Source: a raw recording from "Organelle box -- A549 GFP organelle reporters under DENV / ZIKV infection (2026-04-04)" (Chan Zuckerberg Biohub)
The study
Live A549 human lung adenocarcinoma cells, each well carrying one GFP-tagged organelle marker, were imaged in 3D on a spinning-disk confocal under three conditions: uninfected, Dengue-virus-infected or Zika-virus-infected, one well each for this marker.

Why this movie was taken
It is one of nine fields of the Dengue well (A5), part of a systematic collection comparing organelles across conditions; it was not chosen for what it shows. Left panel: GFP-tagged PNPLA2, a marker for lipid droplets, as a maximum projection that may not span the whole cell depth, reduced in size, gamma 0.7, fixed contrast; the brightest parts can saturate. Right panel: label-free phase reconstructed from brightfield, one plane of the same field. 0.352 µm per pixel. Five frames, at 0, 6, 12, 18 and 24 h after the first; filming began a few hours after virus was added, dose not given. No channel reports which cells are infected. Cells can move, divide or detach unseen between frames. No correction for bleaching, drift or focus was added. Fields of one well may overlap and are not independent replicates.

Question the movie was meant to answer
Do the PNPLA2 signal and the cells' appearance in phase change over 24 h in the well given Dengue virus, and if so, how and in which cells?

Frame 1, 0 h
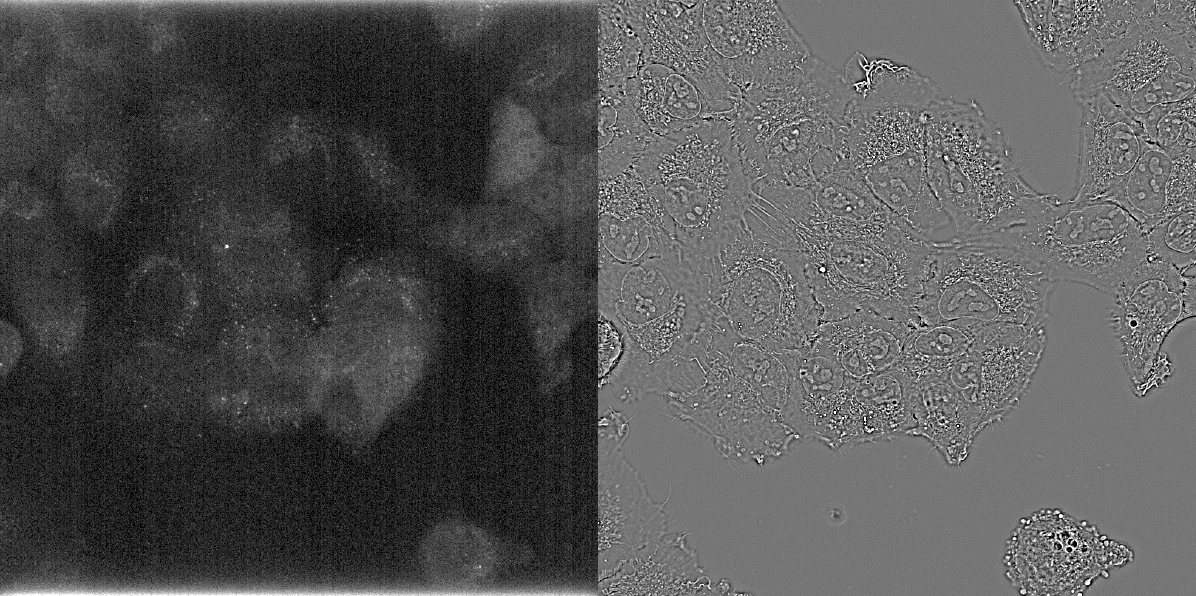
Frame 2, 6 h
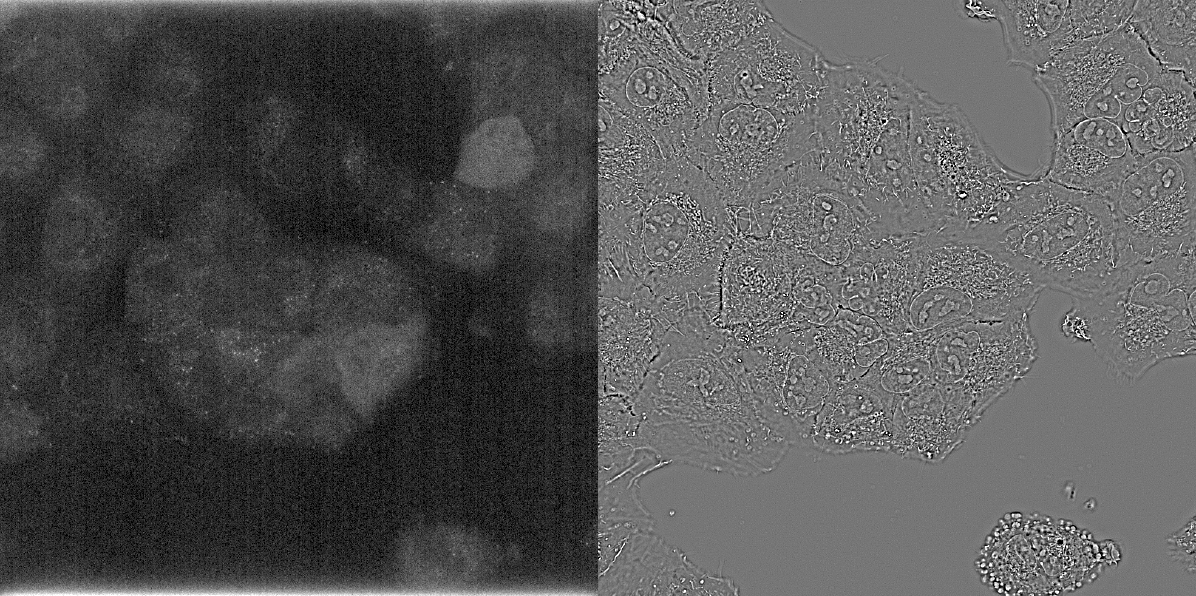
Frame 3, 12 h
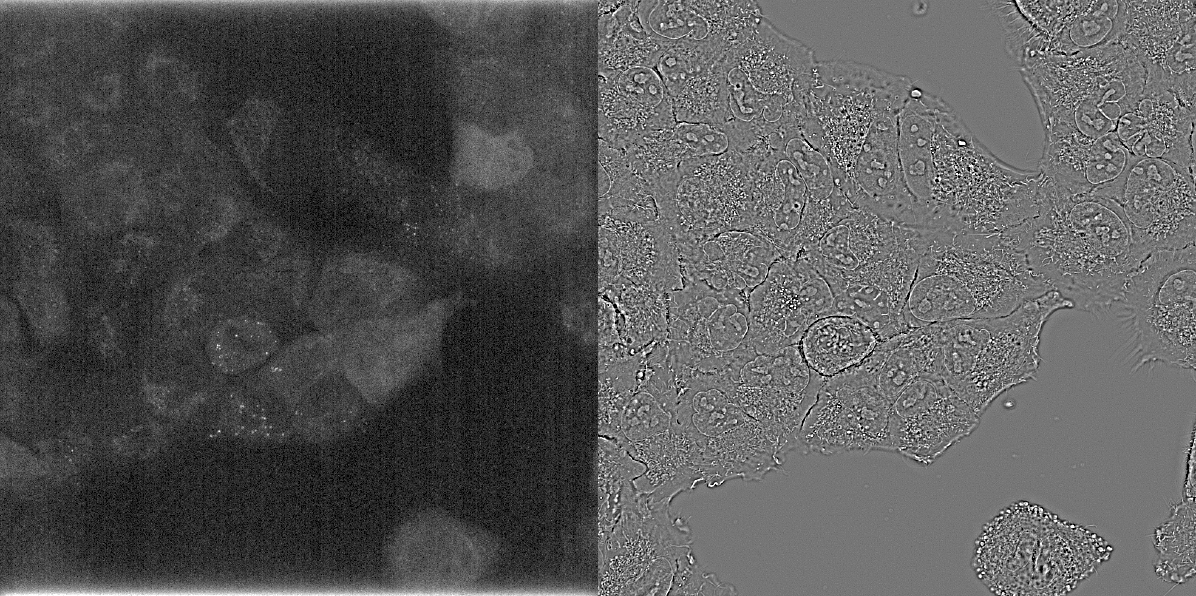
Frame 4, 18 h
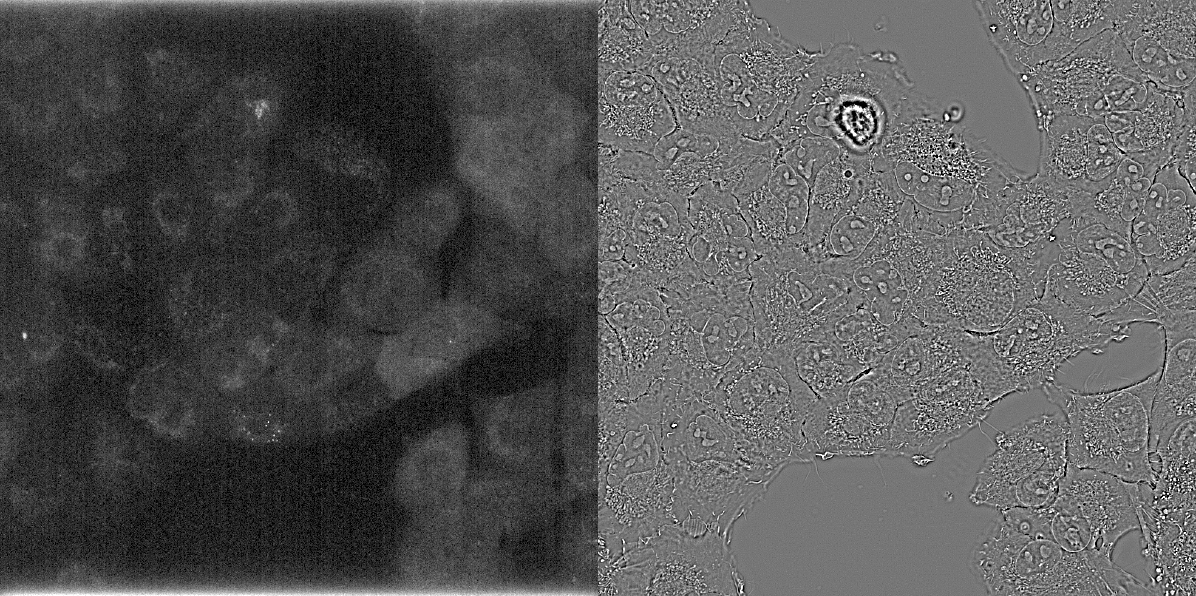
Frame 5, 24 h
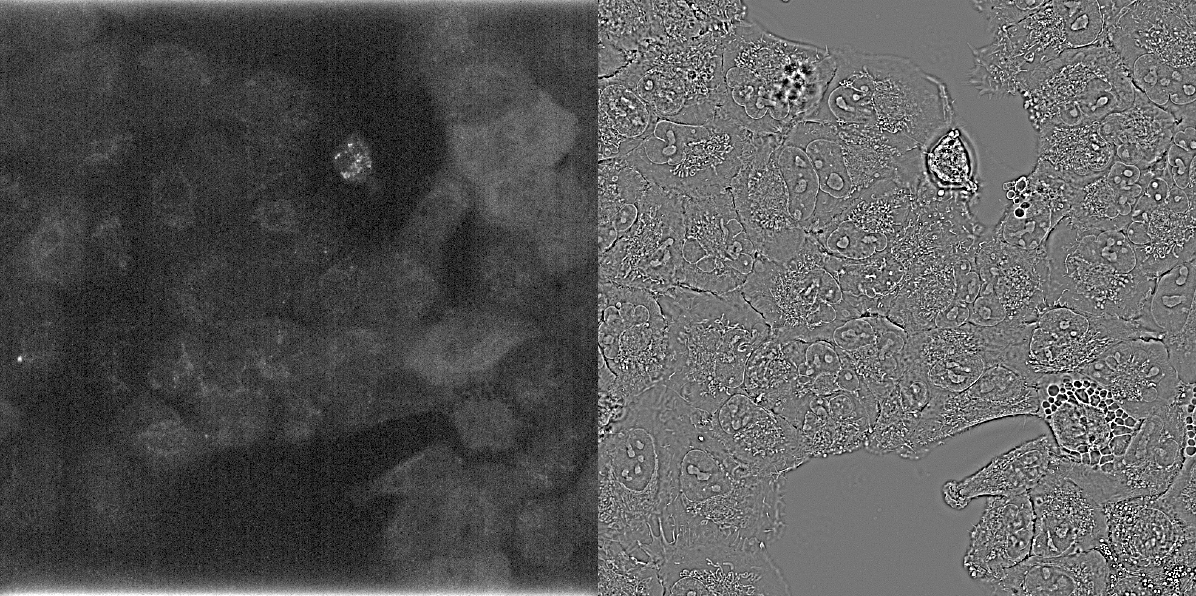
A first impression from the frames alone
Vacuole groups appear in several places in one interval, next to cells that look normal. Seen: three separate vacuole groups are present at 24 h and none is evident at 18 h, while adjoining cells stay flat with clear nuclei. Two groups lie beside cell-free space or recently closed space. Inference: the all-or-none pattern suggests a threshold in individual cells, such as infection stage, cell-cycle state or a free edge, rather than uniform stress from medium or light. The notes report vacuolated cells at 24 h in other Dengue fields and a Zika field but not in two uninfected fields. One well per condition keeps the cause open.

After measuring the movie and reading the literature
Foamy, vacuole-filled cells appear late in virus wells
At 24 hours a few lung cells in three of three fields from the Dengue and Zika wells held large bubble-like compartments while most neighbours looked normal, and none of three fields from the single uninfected well showed such cells, but whether those cells were infected was not tested.

What is missing comes first. No test here shows which cells are infected, what membrane bounds the vacuoles, or whether virus rather than well is the cause; each condition is one well. Those tests cannot be run on these movies.

At 24 h in this Dengue-well field, three places hold dark, bright-rimmed compartments that were not visible at 18 h. Only one is a whole cell: a granular body ringed by dozens of packed lumens, 2.0-4.3 µm wide in the ten that could be segmented. A smaller cluster sits at the upper gap, and a third is cut by the right edge, beside a spot where slits between cells were seen at 18 h. Most neighbours are flat with clear nuclei.

The compartments are probably fluid-filled, but the phase value does not measure that: they read darker than open medium, so filtering contributes. GFP over them is lower than over the cell body and above medium, and no PNPLA2 outlines them; thin rims could be lost in the noisy projection. The phase panel is a single plane, so projection did not create them.

The pattern recurs in 3 of 3 virus-well fields and 0 of 3 uninfected fields by eye at 24 h. A strict lumen detector gave 8, 5 and 3 at 24 h in virus-well fields and 0, 1 and 0 in controls, with a control maximum of 2 at other times. It misses most lumens, and the Zika value is weak. A looser detector separates the wells at all three settings, less at the loosest, but counts granules and is already raised at 18 h. That speaks against a strictly all-or-none onset.

The simplest reading is a late effect of flavivirus infection in individual cells. Zika is known to cause vacuolation linked to swollen endoplasmic reticulum; the nearest paper I opened is PMC7508361, in myoblasts, with PMC6971992 and PMC9555206 citing the original report, which was not readable. What would be new is the same change in live A549 cells given Dengue.

The first reader's threshold is not shown, because frames are 6 h apart and cells need not be in step. A free-edge trigger had one field in its favour and two against, and a Zika-well cell vacuolates without a visible free edge. Cell-cycle state was not testable.

The archive's NCLN (ER) and LAMP1 (lysosome) wells could test vacuole identity; viral antigen staining and replicate wells would test cause.

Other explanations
1. Enlarged endosomes, macropinosomes or lysosomes rather than ER, with or without virus. For: rounded peripheral lumens; methuosis is described in A549 (abstract, PMC9267113). Against: nothing decisive. About 35% as the vacuoles' identity.
2. Well-specific stress (inoculum medium, position, debris) rather than infection. For: one well each. Against: both virus wells show it and the control well does not. About 25-30% as the cause.
3. Gaps between retracting cells, spanned by fibres. For: such a slit exists at 18 h beside this site; large crescents round two cells in ZIKV_3 are dark in GFP and may be gaps, as may the slit-like spaces in the top cell of DENV_0. Against for (a): round closed lumens rimmed on all sides, GFP over them (30.6) above medium (15-20), although out-of-focus light adds to this. About 10% for (a), higher for (c).
4. Lipid droplets. Against: dark in phase where small droplet-like granules are bright, and no PNPLA2 rims visible. Limit: the GFP is a dim, noisy maximum projection in which thin rims could be lost. Under 5%.
5. Focus, drift, projection or display artefact. Phase is one plane, not projected or averaged, so projection cannot create the lumens; a single plane could miss vacuoles at other heights, in controls too. The phase image is strongly filtered: lumens are darker than open medium (46-52 against about 117), which water-filled vacuoles should not be, so part of that darkness is probably overshoot beside bright rims and is not a true index. Against an artefact as the whole cause: sharp normal neighbours in the same frame. Under 3%.

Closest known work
Nearest opened: PMC7508361 (passages read). Zika in primary human myoblasts, strong vacuolation reminiscent of paraptosis by EM at 48 h; says it is open whether this is general to Zika or cell-type restricted. Same: flavivirus-associated vacuolation. Different: cell type, virus, fixed cells, infection established.
PMC6971992 (review, passages read): Zika ER-derived vacuoles and paraptosis, citing Monel. Passages concern Zika, not Dengue.
PMC9555206 (passages read): Zika-induced vacuoles in neural progenitors; cites the HeLa, fibroblast and astrocyte result.
Monel et al. 2017 EMBO J (PMC5470047): NOT readable, known only through these citations. Probably the closest of all; I could not check whether it compared Dengue.
PMC9640912 (passages read): live ER reporter under Dengue; the searched words returned only background on ER remodelling.
PMC8121593 (abstract only): Dengue exposure vacuolates blood monocytic cells, no further replication measured.
PMC5583673 (searched): Zika in kidney cells, no match for vacuoles or Dengue.
PMC9267113 (abstract only): drug-induced methuosis in A549, so these cells can vacuolate without virus.
LEFT AS NEW, if virus is the cause: the change in live A549 cells in a Dengue well, in scattered cells between two frames 6 h apart.

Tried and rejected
Strict closed-lumen detector: supports presence, poor recall, cluster rule failed on the visible foamy cell. Looser detector: better recall but counts granules, depends on setting, and rises in some controls over time, e.g. uninfected_2 0 to 22 and uninfected_6 14 to 17 at setting 1. Free-edge enrichment: no consistent direction. Blurred top cluster as a fourth group: rejected, out of focus. Lipid droplets: disfavoured. Watery content from phase value: dropped as a measurement, because lumens read darker than medium. Dengue-Zika size difference (median 2.86 µm, n=11, in DENV0; 4.31 µm, n=5, in ZIKV3): too few lumens to claim. Early frames (0-12 h) of uninfected fields were checked by detector only, not by eye. No blind count and no cell total.

